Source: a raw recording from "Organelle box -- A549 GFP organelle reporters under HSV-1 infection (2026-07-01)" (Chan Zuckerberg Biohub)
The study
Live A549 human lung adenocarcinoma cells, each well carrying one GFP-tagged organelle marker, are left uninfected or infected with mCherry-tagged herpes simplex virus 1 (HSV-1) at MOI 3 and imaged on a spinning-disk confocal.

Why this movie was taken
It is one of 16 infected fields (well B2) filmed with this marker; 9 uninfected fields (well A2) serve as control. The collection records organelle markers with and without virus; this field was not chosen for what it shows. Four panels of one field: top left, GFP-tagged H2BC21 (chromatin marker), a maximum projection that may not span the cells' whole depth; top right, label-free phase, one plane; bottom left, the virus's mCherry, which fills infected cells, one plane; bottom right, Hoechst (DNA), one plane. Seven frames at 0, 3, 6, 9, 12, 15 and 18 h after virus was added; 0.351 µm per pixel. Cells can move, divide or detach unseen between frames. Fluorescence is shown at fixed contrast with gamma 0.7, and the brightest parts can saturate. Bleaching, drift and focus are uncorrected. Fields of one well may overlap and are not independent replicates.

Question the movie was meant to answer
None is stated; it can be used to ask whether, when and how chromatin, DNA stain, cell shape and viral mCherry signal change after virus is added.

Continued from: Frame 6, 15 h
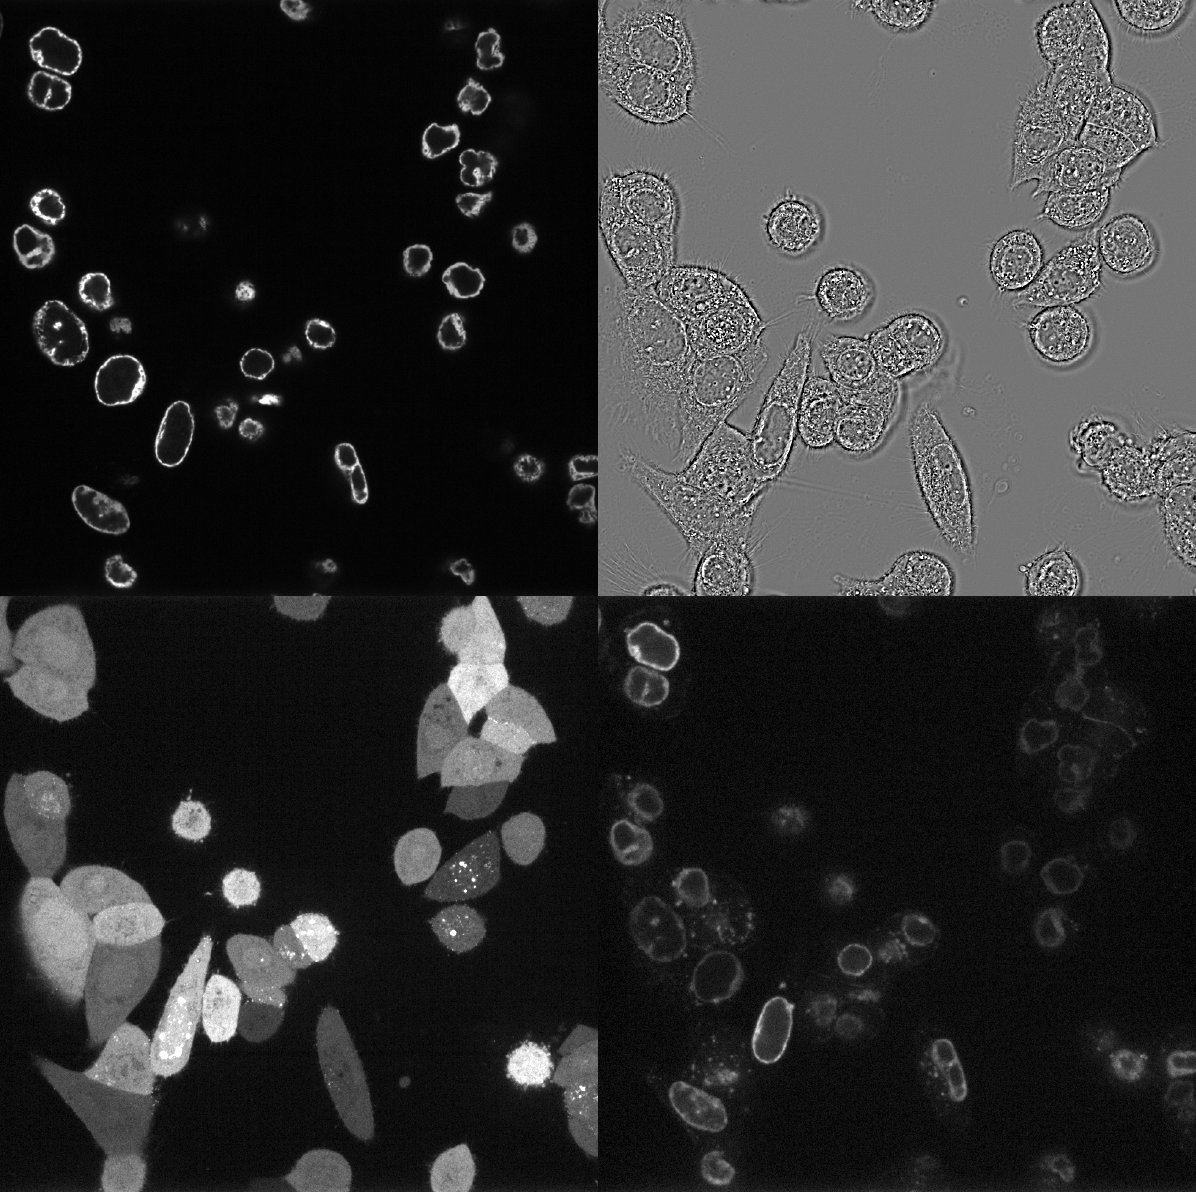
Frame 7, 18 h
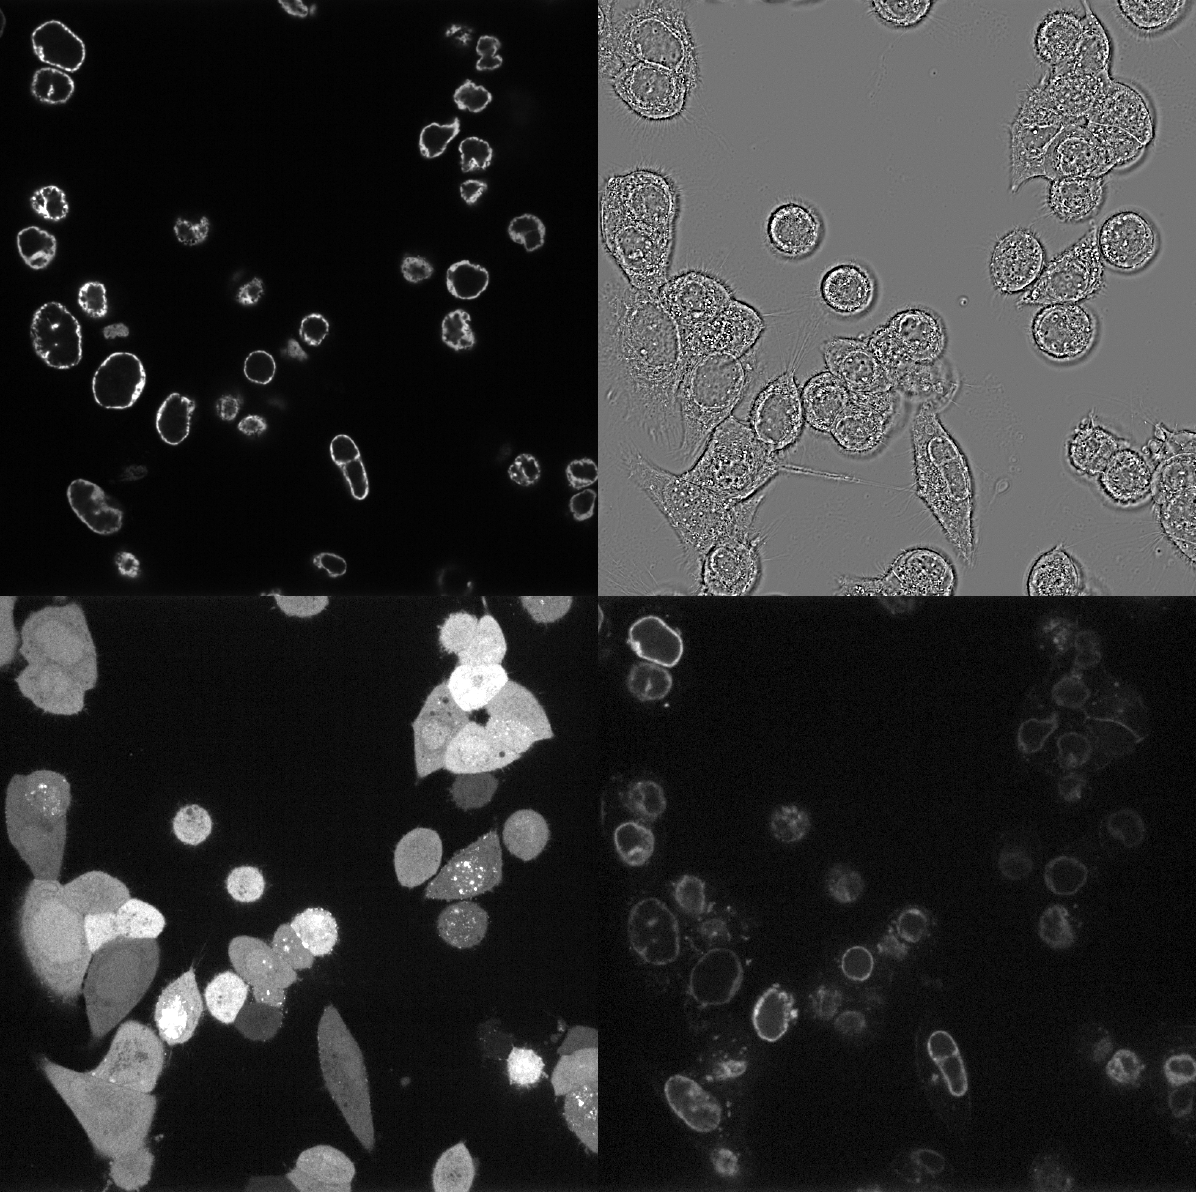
Late infection is now mostly remodelling cell shape and cytoplasm, as few nuclei have chromatin left to displace. The long cell, extended despite its hollow nucleus since 6 h, has finally contracted into a short teardrop with thin retraction fibres. Its H2BC21 ring has shortened from about 25 to 20 micrometres and become dented, probably because the cell's pull on the nucleus has changed. Its separate mCherry puncta have become one bright patch that fills most of the space inside this ring, so it is nuclear rather than beside the nucleus. That could be viral protein or capsids accumulating in the compartment, an aggregate, or puncta crowded together as the nucleus shrank; saturation may also hide separate puncta. In the kite-shaped cell at right, the nuclear puncta enlarged slightly without such collapse.

The spindle nucleus has grown by about a quarter in area while keeping its septum, so recently formed compartments may still be expanding. In the upper-left pair the older divider is reduced to an isolated clump, so those cavities have probably merged. In the upper-right island, mCherry has risen and one nucleus is drawn to a point.

mCherry remains confined within most cells, so widespread lysis is not evident by 18 h. Long-hollowed flat cells persist beside rounded ones, so rounding follows chromatin displacement by very different delays.

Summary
HSV-1 turned host nuclei into shells of chromatin around histone-free spaces, probably viral replication compartments. At 0 h, H2BC21 filled nuclei as a mesh and no cell showed mCherry. By 3 h, large gaps had given way to small round holes, and one nucleus was already hollowing. At 6 h, mCherry was faint over about a quarter of the cell area, several nuclei had large cavities, and islands were breaking into rounded or blebbing cells.

By 9 h, mCherry had risen steeply and many nuclei were rings with leftover clumps or septa. Delayed cells followed: the right-hand column by 12 h and the spindle cell between 12 and 15 h. Hoechst showed the same rims, so host DNA moved with its histones. In the long and kite-shaped cells, bright mCherry puncta formed and enlarged inside the hollowed nuclei.

From 15 to 18 h, chromatin changed little in most cells, while mCherry kept rising in many and the long cell contracted. Cells ran the sequence on different clocks, probably through differences in viral dose, entry time or cell state. mCherry stayed within most cells, so mass lysis was not evident.

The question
The movie answers this largely, with its controls. Chromatin moves to the nuclear rim, from scattered cavities at 6 h to widespread rings by 12 h and almost universal ones by 15 h; uninfected fields keep their mesh to 18 h. The small holes at 3 h also exceed those in controls. Hoechst shows the same rims, but it dims in controls too, so only its faster early loss could be infection, and rounding out of the plane may explain that. mCherry level goes with hollowing at 9 h in three infected fields, then no longer at 12 and 15 h, when nearly all nuclei are hollow. Cell-covered area falls from about 67 to 45%, whereas uninfected islands spread and divide; no mitosis was evident in this field. Flat cells with hollow nuclei persist to 18 h.

Some edge cells already blebbed at 0 h, so early rounding of single cells stays ambiguous. Three-hour gaps blur the order of events, and replication itself was not labelled.

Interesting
1. Chromatin septa can delay compartment merging. One upper-left nucleus has a complete divider at 12 h, a strand attached at one end at 15 h and only a clump at 18 h; the spindle nucleus keeps its septum from 15 to 18 h. Elsewhere, compartments coalesced around 4 h [PMC6832731]. Confidence is moderate, as limited depth may mislead. Test with fast 3D imaging of labelled ICP8.

2. The cavities stay dim in Hoechst even late, at about 40% of the rim. Nucleoli in uninfected cells keep a similar share, so out-of-focus light could explain all of it. If viral DNA fills the cavities, its GC-rich sequence may bind this AT-preferring dye poorly, or it may be dilute. Test with EdC labelling or viral-genome FISH.

3. Some mCherry puncta are nuclear. They may be viral-protein assemblies or aggregates; a tagged capsid protein can aggregate in nuclei [PMC3432071], but what this mCherry is fused to is not given. Confidence in the position is good, in identity low. Test by staining capsid protein and ICP8.

4. One left-island nucleus grows about 30% in area from 9 to 18 h as its cavity expands. Infected Vero nuclei also gain volume, from about 690 to 1030 cubic micrometres by 12 h [PMC6832731], but flattening is not excluded here. Test with 3D volumes in infected and control cells.

